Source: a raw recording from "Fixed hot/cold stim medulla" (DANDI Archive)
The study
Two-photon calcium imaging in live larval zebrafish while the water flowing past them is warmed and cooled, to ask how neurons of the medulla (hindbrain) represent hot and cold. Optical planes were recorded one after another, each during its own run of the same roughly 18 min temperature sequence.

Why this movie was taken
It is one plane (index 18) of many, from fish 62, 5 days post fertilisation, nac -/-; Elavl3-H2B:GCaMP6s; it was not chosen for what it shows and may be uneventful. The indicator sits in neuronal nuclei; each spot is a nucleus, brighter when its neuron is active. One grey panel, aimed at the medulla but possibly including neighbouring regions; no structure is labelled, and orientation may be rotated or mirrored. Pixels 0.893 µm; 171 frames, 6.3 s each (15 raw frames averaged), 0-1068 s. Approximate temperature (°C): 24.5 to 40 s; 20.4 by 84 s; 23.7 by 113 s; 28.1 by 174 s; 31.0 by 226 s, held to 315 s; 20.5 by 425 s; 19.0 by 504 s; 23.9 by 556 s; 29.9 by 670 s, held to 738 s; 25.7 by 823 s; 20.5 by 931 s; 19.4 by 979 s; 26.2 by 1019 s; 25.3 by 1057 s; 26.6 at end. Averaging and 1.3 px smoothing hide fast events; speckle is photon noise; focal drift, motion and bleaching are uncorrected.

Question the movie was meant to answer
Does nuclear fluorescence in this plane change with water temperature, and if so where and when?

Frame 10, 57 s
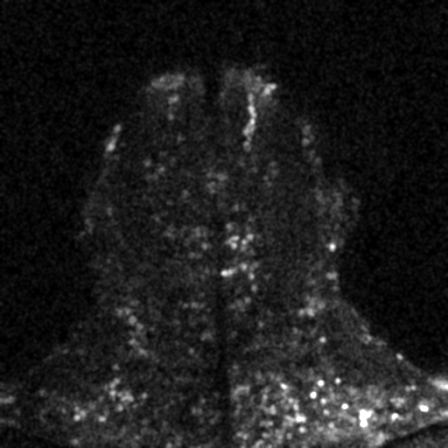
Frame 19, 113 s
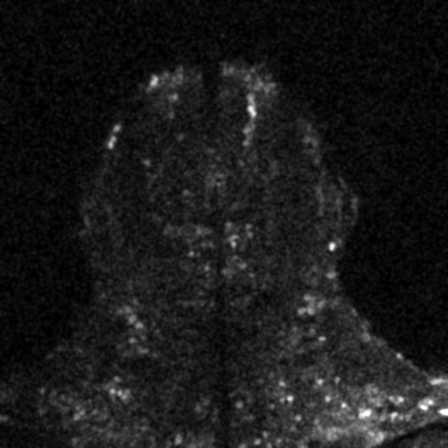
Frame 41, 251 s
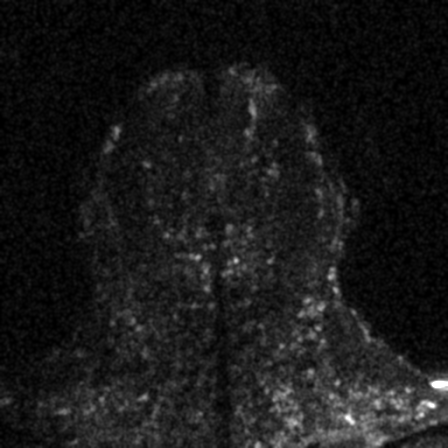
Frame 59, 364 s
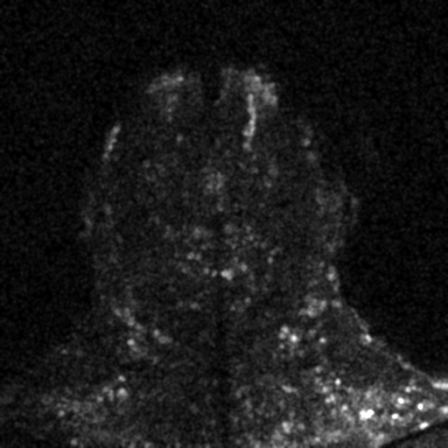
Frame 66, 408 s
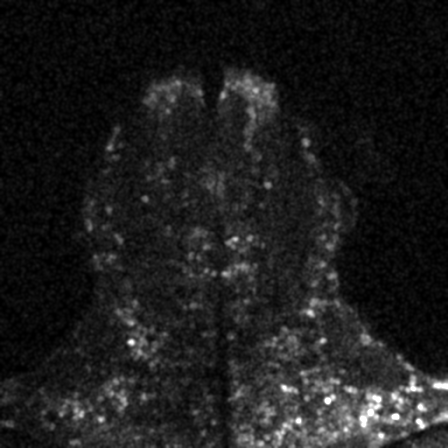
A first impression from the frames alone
Cooling response that depends on thermal range and then adapts. The wide end brightens in all three coolings (peaks at 69, 427 and 923 s) once water falls below about 24 °C. It stays flat through the equally real cooling from 31 to 24.4 °C and from 30 to 25 °C. It has mostly decayed by 480 to 505 s, although the water is then at its coldest. A pure rate detector should respond in the warm range, and a pure cold detector should persist at 19 °C. The frames suggest a gated rate signal: falling temperature counts only below a set point near the holding temperature. The gating is my inference. Movement provoked by cooling is an alternative.

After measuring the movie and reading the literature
Fish hindbrain cooling signal is strongest when cold
In two young zebrafish, many neurons in and around the hindbrain brighten more as water cools through 23-20 °C than through 28-25 °C in the same steady ramp, and in most the signal partly fades while water stays cold.

What was not tested comes first. There is no tail record, only one holding temperature (about 24.6 °C), and temperatures are interpolated from the caption. Cause, mechanism and any set point therefore remain inference.

What is seen is that cooling excites many nuclei at the wide end and elsewhere in this plane. The wide end brightens in all three coolings on both sides, and 111 of 406 nuclei do so each time, against about 3 by chance. The informative test lies inside the second cooling. Nuclei were chosen from coolings 1 and 3 only. In 156 of 180, the response at 23-20 °C exceeded that at 28-25 °C, with means of 0.78 and 0.05 dF/F. Across six movies from two fish, this holds in 913 of 1126 nucleus-records, some possibly the same neuron seen in neighbouring planes.

The first reader's stronger statements hold only in part. Flatness in the warm range belongs to this plane: 542 of 1126 records already rise there, and only 472 have a warm part under a quarter of the cold part. The onset is therefore graded, at 26-27 °C in the other planes. Decay in the cold is also partial. After cooling 2, 579 of 922 records fall below half of peak; after cooling 3, only 384 of 1065 do. In fish 95, held near 18.2-18.6 °C, the mean fell to about 15% of peak, which is the best evidence for adaptation.

The population signal is poorly described by rate, coldness, their sum or a drop from recent temperature. It is well described by adapting cold or by rate multiplied by coldness. Single nuclei do not decide between these two: adapting cold wins in 649 of 1126 and loses in the main movie. A further 434 are fitted as well or better by a pure model, so the population is mixed.

Averaging to 6.3 s and slow nuclear indicator kinetics smooth the traces and hide brief swims, but cannot make a same-ramp difference lasting a minute. Averaging nuclei can make a mixture look gated, which is why single nuclei were tested. Drift does not track the signal. The median over all nuclei also rises, by 0.04-0.68, so some scattered light is likely. Removing event signals leaves the cold rise intact, but that regressor may be weak and cold-specific movement is not excluded.

The nearest opened paper, PMC8374708, shows mouse spinal cells whose cooling response follows end temperature and fades in held cold. Cold-excited zebrafish hindbrain cells are also known (PMC10310322). This is a new case of a known kind.

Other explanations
1. Gated rate detector (first reader), about 25%. For: equals adapting cold in the main movie per nucleus (median held-out r 0.55 against 0.54). Against: fitted on fish 62 it transfers less well to fish 95 (0.78-0.79 against 0.87). The stimulus barely separates the two.
2. Mixture of plain tonic-cold and plain rate cells whose average looks gated, about 15%. For: 434 of 1126 records are fitted best by a pure model. Against: 692 are not, and rate x coldness also appears in single nuclei.
3. Movement provoked by cooling as the whole cause, about 10%. For: event cells also rise in the cold; 12-27% of cool cells are event cells; 961 s may be an event. Against: 45-97 cool nuclei per plane have low correlation with warm-water events and still respond (chosen for low correlation, so partly circular); removing an event signal taken from non-cool nuclei leaves 1.00-1.03 of the cold rise (the regressor may be weak). No tail record.
4. Indicator brightness, focus, drift or scattered light as the whole cause, under 3%. For: the median over all nuclei also shifts up, 0.04-0.68 by movie, so some background spread is likely. Against: 14-27% of nuclei dim, and the signal falls while water is still cold.
5. Drop from recent temperature, about 5% (r2 0.76-0.77).
6. Non-linear H2B:GCaMP6s hiding weak warm firing: contributor, about 25% (established knowledge plus inference). Probabilities for 5 and 6 overlap the others.

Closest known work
Nearest: PMC8374708 (opened), mouse lamina I projection neurons. Same: cooling responses follow end temperature rather than rate and decline in held cold. Differs: mouse cord, 32 °C skin, ramps of 0.2-2 °C/s. It cites Ran et al. for cold responses to change.
PMC10310322 (opened), larval zebrafish. Same: cold-excited neurons mainly in hind- and midbrain, cooling cells in forebrain, many non-linear. Differs: 22-30 °C random waves, 10 s receptive fields; passages read describe no range-dependent cooling response.
PMC9946826 (opened), mouse cortex: transient and sustained cool cells, cooling coded as relative change. Differs: here cooling at under 0.15 °C/s works and absolute range matters.
PMC12151342 (opened), zebrafish behaviour at 25-28 °C; no cold coding in passages read.
PMC10624821 (abstract only), fly ON responses independent of absolute temperature.
Left as new: both properties together in larval zebrafish hindbrain under slow cooling, with a within-ramp warm control, in 2 fish.

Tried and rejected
Pure tonic, pure rate, additive and relative-drop models for the population mean. Adding a tonic term to the gate: no gain. Sharp threshold at 24 °C as a general rule. Drift, saturation, repeated frames. Movement as sole cause, within the limits stated. Per-nucleus choice between adapting and gated models: not decided. The anatomical identity of the wide end was not settled.

